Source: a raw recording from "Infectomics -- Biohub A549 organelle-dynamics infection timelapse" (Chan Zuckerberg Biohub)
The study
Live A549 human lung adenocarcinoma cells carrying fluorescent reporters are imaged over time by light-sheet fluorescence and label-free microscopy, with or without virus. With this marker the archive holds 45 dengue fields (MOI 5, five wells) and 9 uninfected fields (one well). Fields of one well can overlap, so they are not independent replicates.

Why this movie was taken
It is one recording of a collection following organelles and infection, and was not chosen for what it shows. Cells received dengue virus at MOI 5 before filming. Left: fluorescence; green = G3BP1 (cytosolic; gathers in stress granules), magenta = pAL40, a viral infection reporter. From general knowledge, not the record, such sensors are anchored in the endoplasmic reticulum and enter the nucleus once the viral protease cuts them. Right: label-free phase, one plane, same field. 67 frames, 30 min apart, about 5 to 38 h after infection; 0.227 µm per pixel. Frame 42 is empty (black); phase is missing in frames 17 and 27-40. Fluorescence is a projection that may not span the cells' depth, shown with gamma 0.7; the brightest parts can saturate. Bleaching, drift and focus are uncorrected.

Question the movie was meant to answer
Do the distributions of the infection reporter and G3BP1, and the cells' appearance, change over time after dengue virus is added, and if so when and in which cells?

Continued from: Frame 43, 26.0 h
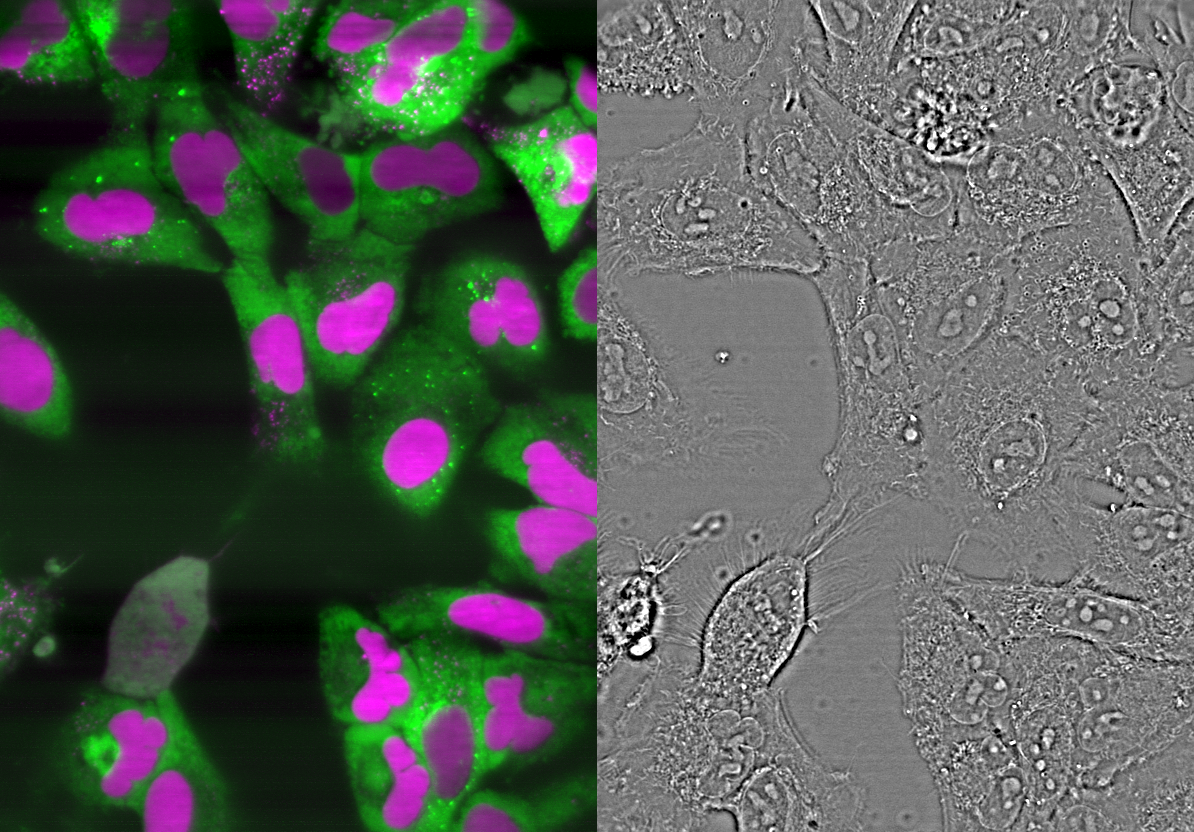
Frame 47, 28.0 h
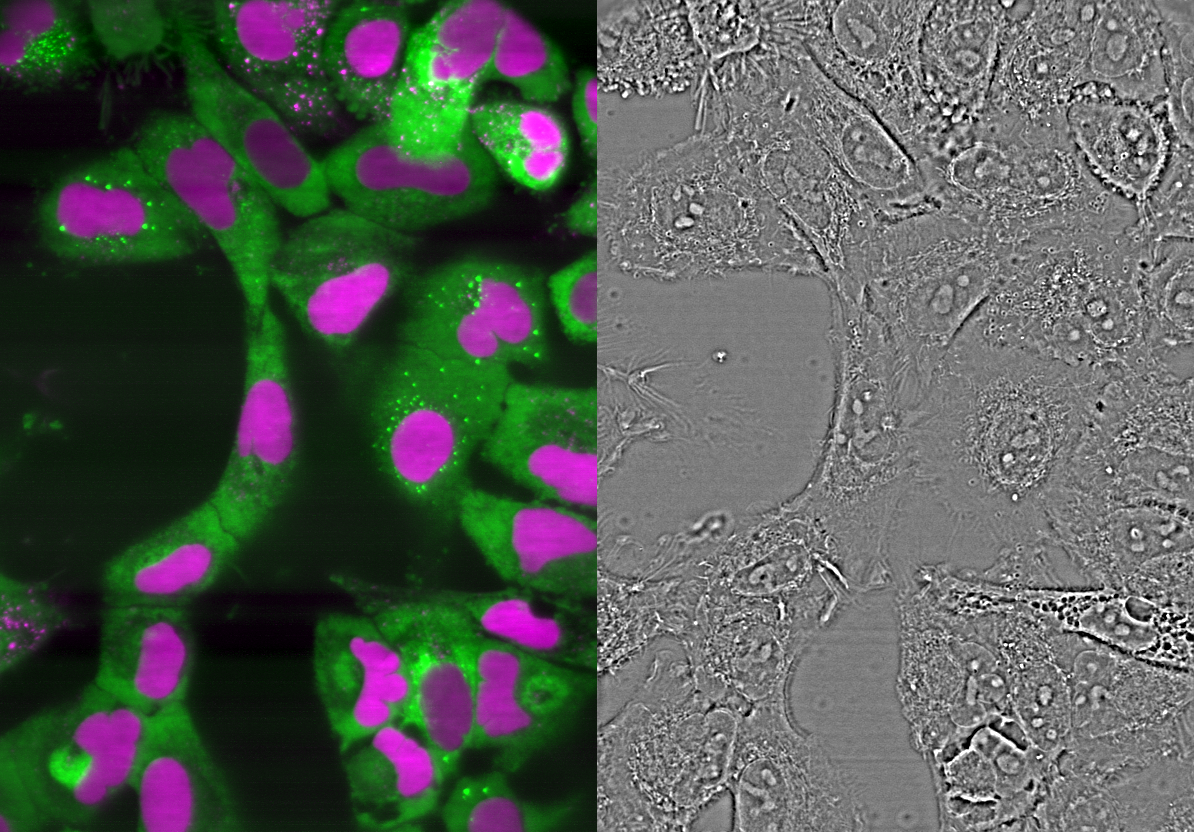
The contracted lower-left cell was in mitosis, so a strongly pAL40-positive cell still completes division at this late stage. It rounds fully by 26.5 h, yields two daughters with pAL40 already regathering in their nuclei by 27.0 h, and both daughters respread by 27.5 h. This rules out the nuclear-rupture death I had left open.

Probable stress granules persist in some cells rather than clear. In the cell right of centre, some foci enlarge and crowd around the nucleus by 26.5 h, but many stay small through 28.0 h, so fusion is limited. The lobed-nucleus neighbour keeps its foci, as does the left cell of the upper-left pair; its partner, which had cleared most of them by 26.0 h, stays nearly smooth.

Other cells now form cytoplasmic vacuoles. From 27.5 h the lower cell of the bottom-centre group is ringed by slit-like cavities that exclude G3BP1, with cytoplasm outside them. The elongated cell above the group narrows and fills with vacuoles by 28.0 h, its nucleus still intact and pAL40-positive. Swollen ER or endosomes could produce these; the related Zika virus vacuolates some cells with dilated ER (PMC7508361), but the link here is unproven. The G3BP1-rich cell at the right edge contracts by 28.0 h. None of these cells has clearly died.

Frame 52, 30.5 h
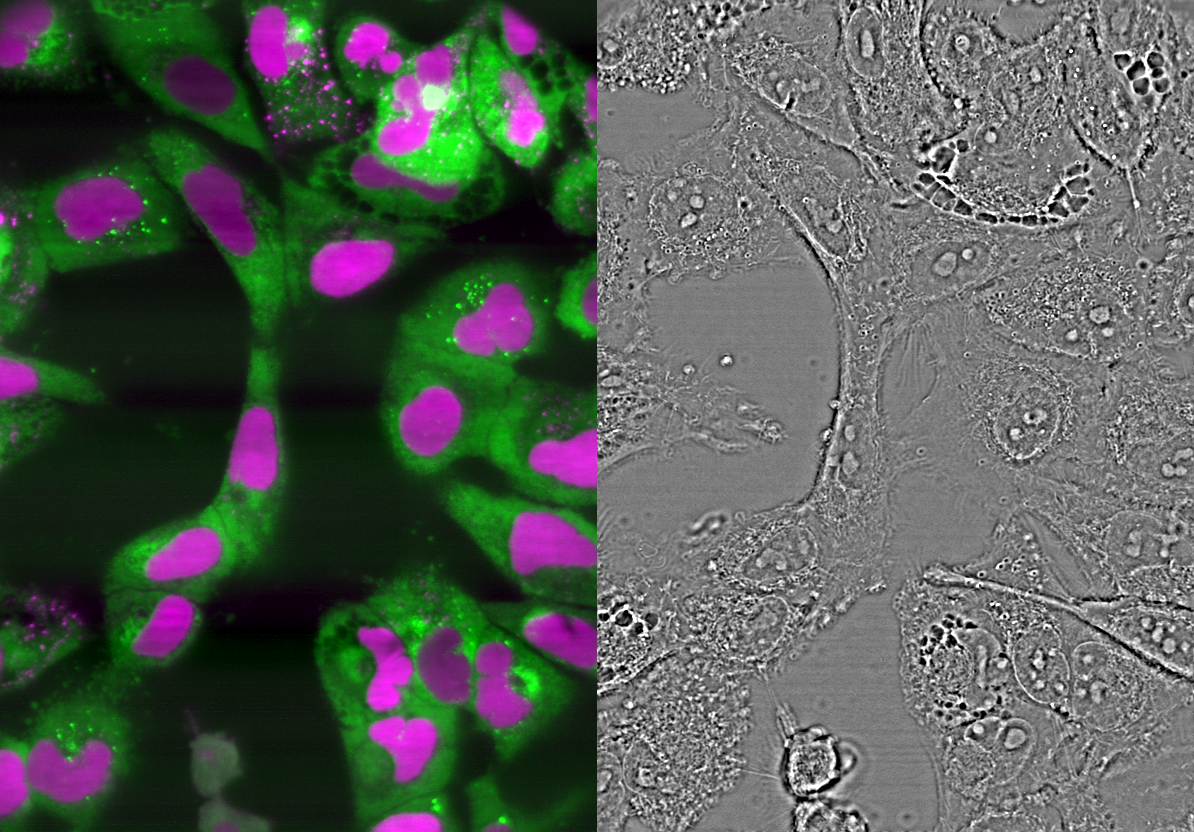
Cytoplasmic vacuolation and stress-granule state both prove reversible in strongly pAL40-positive cells. The narrowed cell above the bottom-centre group loses most of its large vacuoles by 29.5 h and stays attached; the cavities around its lower neighbour shrink and mostly close by 29.0 h, and the G3BP1-rich right-edge cell respreads. New vacuoles that exclude G3BP1 swell from 29.5 h around the edge of the elongated-nucleus cell in the upper group, and by 30.0 h in the upper-left cell of the bottom-centre group. Macropinosomes, swollen endosomes or ER could produce them; the markers cannot distinguish these.

The cell right of centre clears most granules between 28.5 and 29.5 h and is smooth by 30.0 h, without loss of nuclear pAL40, while its lobed-nucleus neighbour keeps foci. The dim-nucleus upper touching cell, smooth since about 20 h, forms a few small foci again at 28.5 h that are mostly gone by 29.5 h, so one cell can mount the response twice. In other cells dengue represses host translation without granules (PMC5225315), so clearing need not mean that translation has recovered.

At lower left, a cell loses its concentrated nuclear pAL40 and becomes spindle-shaped by 30.0 h, then two dim rounded bodies by 30.5 h. This is probably division, but their blebs leave death possible until nuclei rebuild.

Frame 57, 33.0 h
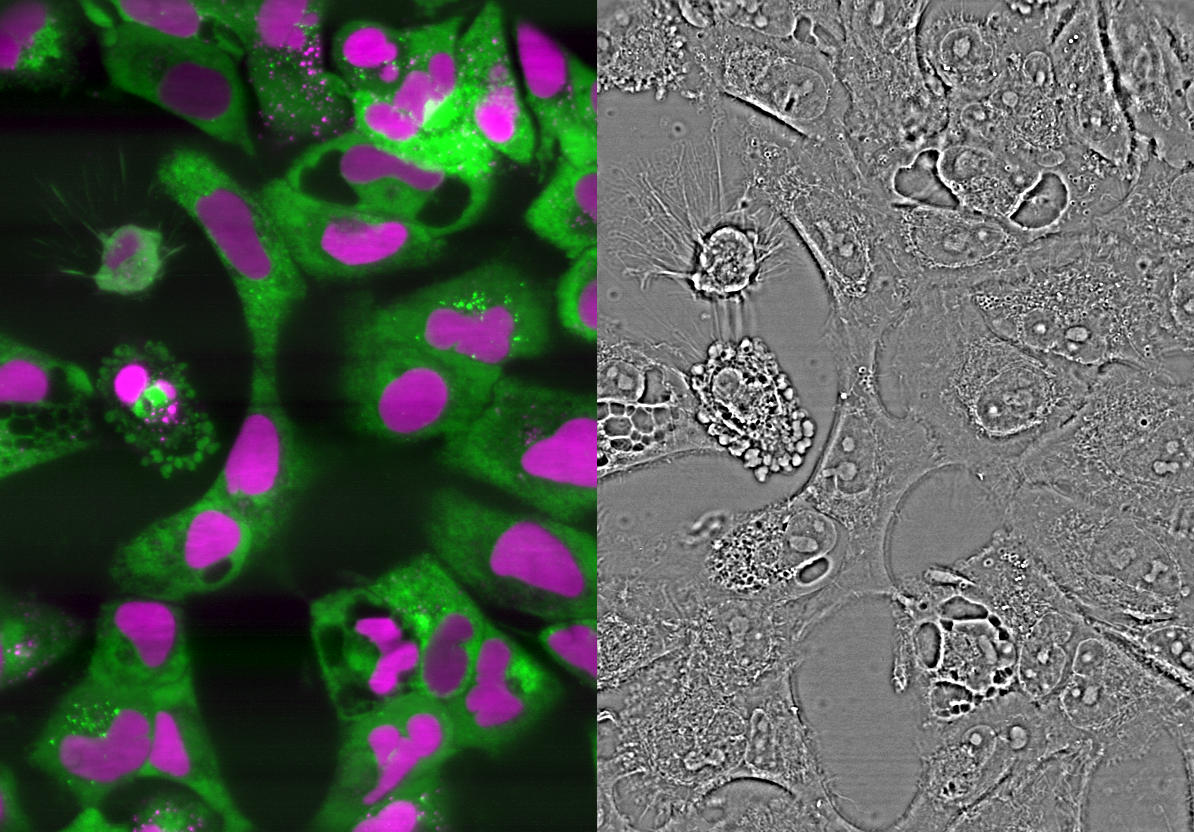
The probable division at lower left is confirmed: one daughter has respread with pAL40 back in its nucleus by 31.0 h, so its blebs were not death.

A vacuolated cell with very intense nuclear pAL40 and G3BP1 packed beside the nucleus migrates in from the left edge from about 31.0 h. By 33.0 h it has shed its spread form, its nuclear signal has drawn into compact bodies, and blebs cover it. This could be early apoptosis, but phase still shows a bounded nucleus, so reversible blebbing under high contractility is also possible. The cell it had touched, the left one of the upper-left pair, has carried granules since 24.0 h; it gathers its foci by 32.5 h and is then a ball on retraction fibres without clear foci. Its pAL40 is dimmer but still concentrated in a shrunken nuclear patch, unlike the mitotic balls here, which mix it through the cell. Death is therefore more likely than division, though two daughters would overturn that.

Elsewhere vacuoles grow, probably by fusing: the many small ones in the upper elongated-nucleus cell become two large cavities by 32.5–33.0 h, and those in the bottom-centre group also enlarge. Such swelling resembles endosomal or macropinosome fusion, but its origin and link to virus remain unproven. The lobed-nucleus cell keeps its granules.

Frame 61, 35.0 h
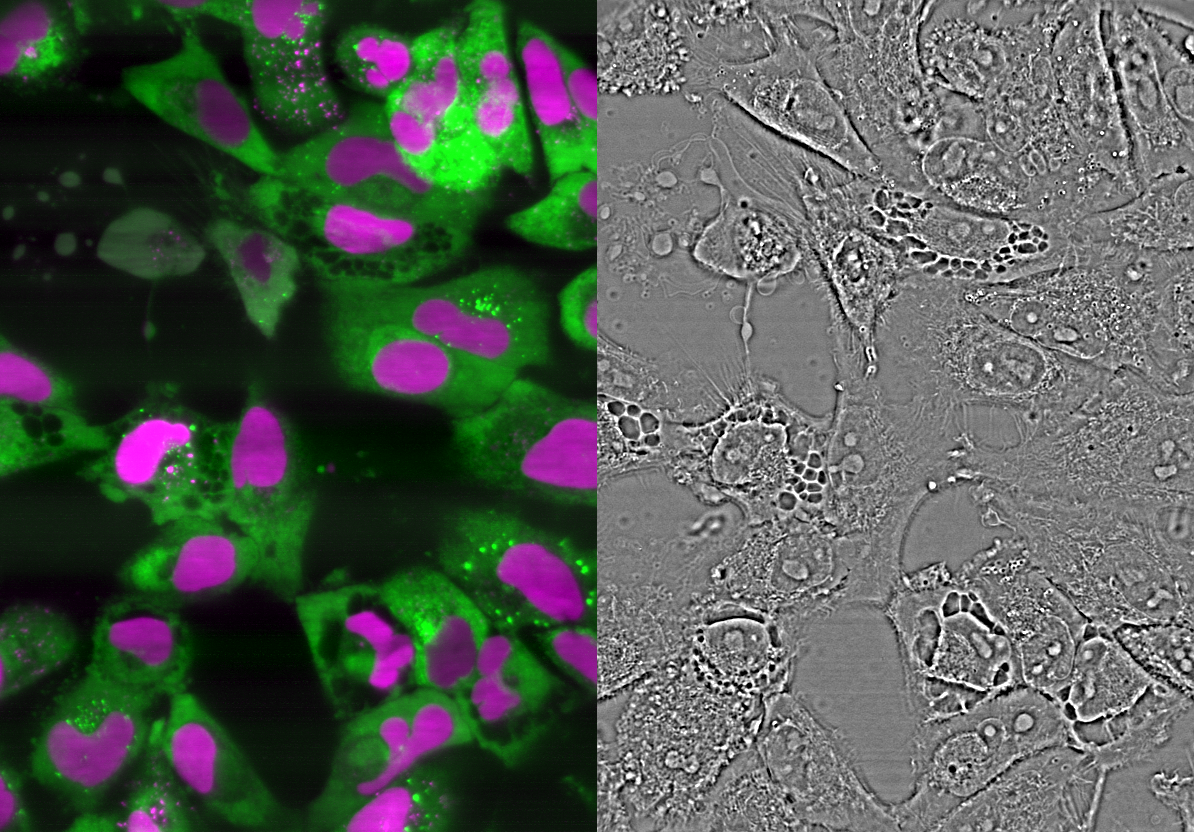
The heavily blebbed, strongly pAL40-positive left cell recovers, so its blebbing was reversible: the blebs largely retract by 34.0 h, its compact nuclear bodies give way to a large, intense nucleus, and by 35.0 h it is spread again, with vacuoles and scattered G3BP1 foci.

The granule-bearing cell that balled up beside it was dying, not dividing. No daughters form; diffuse G3BP1 and pAL40 fade, the nuclear outline is lost by 34.0 h, and by 35.0 h a pale, swollen body with beaded remnants remains. Membrane rupture leaking soluble proteins would explain this, as would secondary lysis after apoptosis. The elongated cell next to it contracts abruptly by 34.5 h, its nucleus shrinking as both signals dim, probably the next death. This is the other upper-left cell, which held granules from 19.5 h and had lost most of them by 26 h, so clearing them did not protect it.

Vacuolation shifts between cells: the elongated-nucleus cell loses its large cavities by 35.0 h, while its lower neighbour fills with small ones from 34.0 h. New G3BP1 foci appear around the bright nucleus at lower right by 34.5 h.

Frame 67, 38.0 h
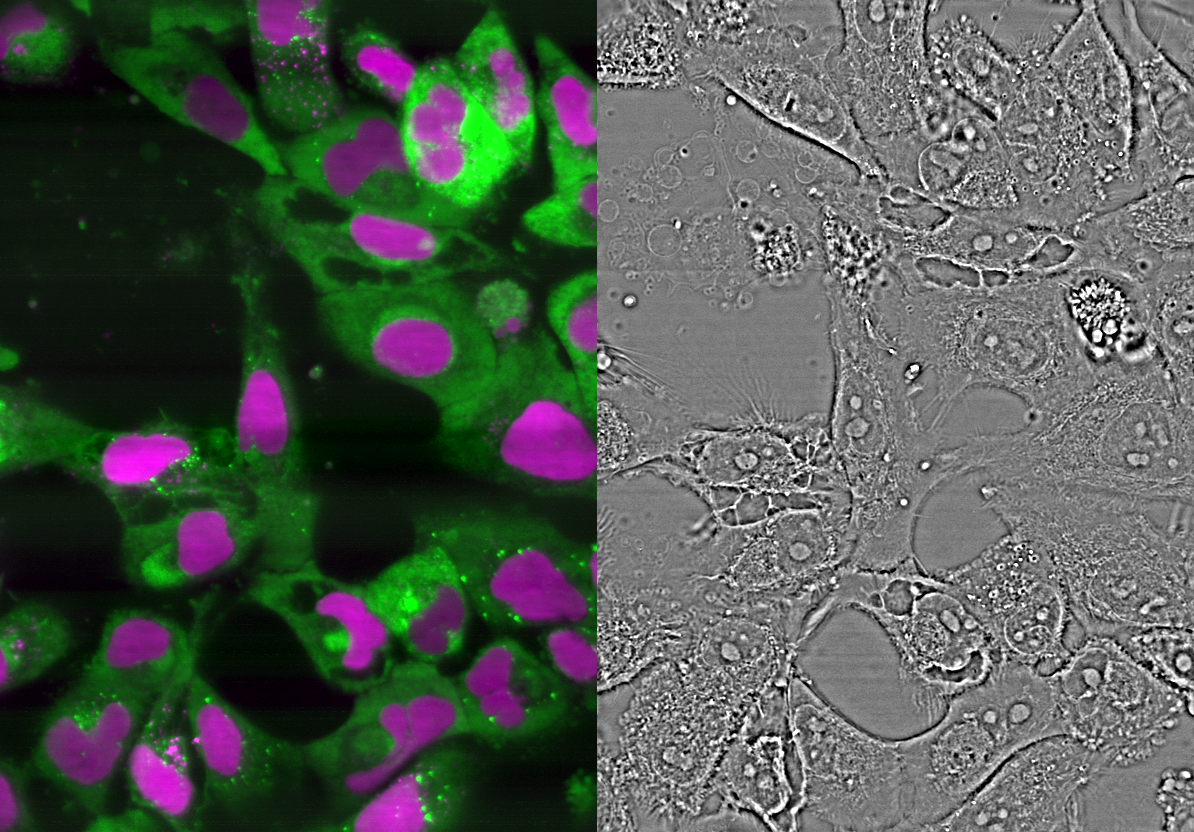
The lobed-nucleus cell, which had held probable stress granules for most of the time since about 22 h, now dies. It is still spread with foci at 36.0 h; by 36.5 h it is a rounded, blebbed body with its pAL40-positive nucleus in pieces, and by 38.0 h it is dim, with a small nuclear remnant. Such rapid rounding and nuclear fragmentation suggest apoptosis. Its touching neighbour, which cleared its granules by about 29.5 h, stays spread with an intact nucleus and smooth G3BP1. Granule persistence does not reliably set fate, however: the contracted elongated cell, mostly granule-free since about 26 h, loses its fluorescence by 36.0 h, confirming its death, probably as its membrane failed, while the lower-right cell survives with foci.

The cell below the dead elongated one extends a long process into the vacated space. The many small vacuoles in the upper group become a few large cavities by about 37 h, supporting fusion. The recovered left cell stays attached. No division is evident, and strong nuclear pAL40 still accompanies both survival and death.

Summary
Dengue translates its polyprotein at the endoplasmic reticulum; its protease should release pAL40 into nuclei, while G3BP1 condenses with stalled mRNAs when translation initiation is blocked. At 5 h, A549 nuclei were poor in pAL40 and G3BP1 was smooth. Nuclear pAL40 rose from about 8–9 h and was strong in most cells by 20.5 h, with one touching cell starting only at 13.5–14 h. Probable stress granules appeared in one cell at 12.5–13.0 h, then in a changing minority; some dissolved within hours, others lasted many hours, and one cell formed them twice. They formed in cells with dim and with bright nuclei. Cells kept dividing to about 31 h, mixing pAL40 at envelope breakdown and regathering it in daughter nuclei. Individual deaths began around 18.5 h and continued to 36.5 h, often with blebbing and nuclear fragmentation, although one heavily blebbed cell recovered. From 27.5 h, some cells formed reversible vacuoles. At 38 h most remained attached, so the field shows asynchronous stress and loss, not collective collapse.

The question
The movie answers when and in which cells; other wells help with why. Nuclear pAL40 is low at 5.0 h, raised in many cells by 13.5 h and strong in most at 20.5, 26.0 and 38.0 h. G3BP1 changes in a subset: lower left at 13.5 h, upper left and upper right at 20.5 h, right of centre at 26.0 h and lower right at 38.0 h. Phase shows blebbed remains at 26.0 and 38.0 h, and vacuoles at 38.0 h. In two fields of the uninfected well, nuclei stayed darker than cytoplasm to 38 h, dividing cells rebuilt dark nuclei, and no comparable granules or vacuoles were seen in the frames examined. Two other dengue wells showed the nuclear rise, G3BP1 foci and blebbed remains, and vacuoles were plain in one of them. A similar reporter turns nuclear from about 8 h after dengue and not in mock infection (PMC9640912). Leakage, imaging stress or mitosis alone therefore does not explain the pAL40 change; it follows dengue addition. Less is settled for granules, vacuoles and death: there is one control well, control deaths were not counted, no stain shows which cells were productively infected, and missing phase obscures several deaths.

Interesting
First, granule persistence does not predict fate simply. Of two touching cells, the one that cleared granules by about 29.5 h survived, while its neighbour kept them and died by 36.5 h. But in the upper-left pair one cell kept granules from 24 h and died, and its partner lost most by 26 h and died soon after; the lower-left cell also died after largely clearing. Elsewhere dengue suppresses granules while still repressing host translation (PMC5225315), so granules may be a poor readout of translation here. Track many cells with a caspase reporter and a translation assay, and use ISRIB to shorten the granule phase.

Second, pAL40-rich cells divide and refill daughter nuclei within about half an hour, whereas uninfected daughters rebuild dark nuclei. Division is certain; productive infection of those cells is not. Daughters may inherit cleaved reporter rather than make new protease. Add protease inhibitor before mitosis, then stain the tracked daughters for NS3 and double-stranded RNA.

Third, G3BP1-excluding vacuoles enlarge, probably fuse, and sometimes disappear, without immediate death. Reversibility is fairly certain; their origin is not. Dextran uptake with endosomal and ER markers would separate macropinosomes from swollen endosomes or ER; scoring all uninfected fields would test dependence on virus.

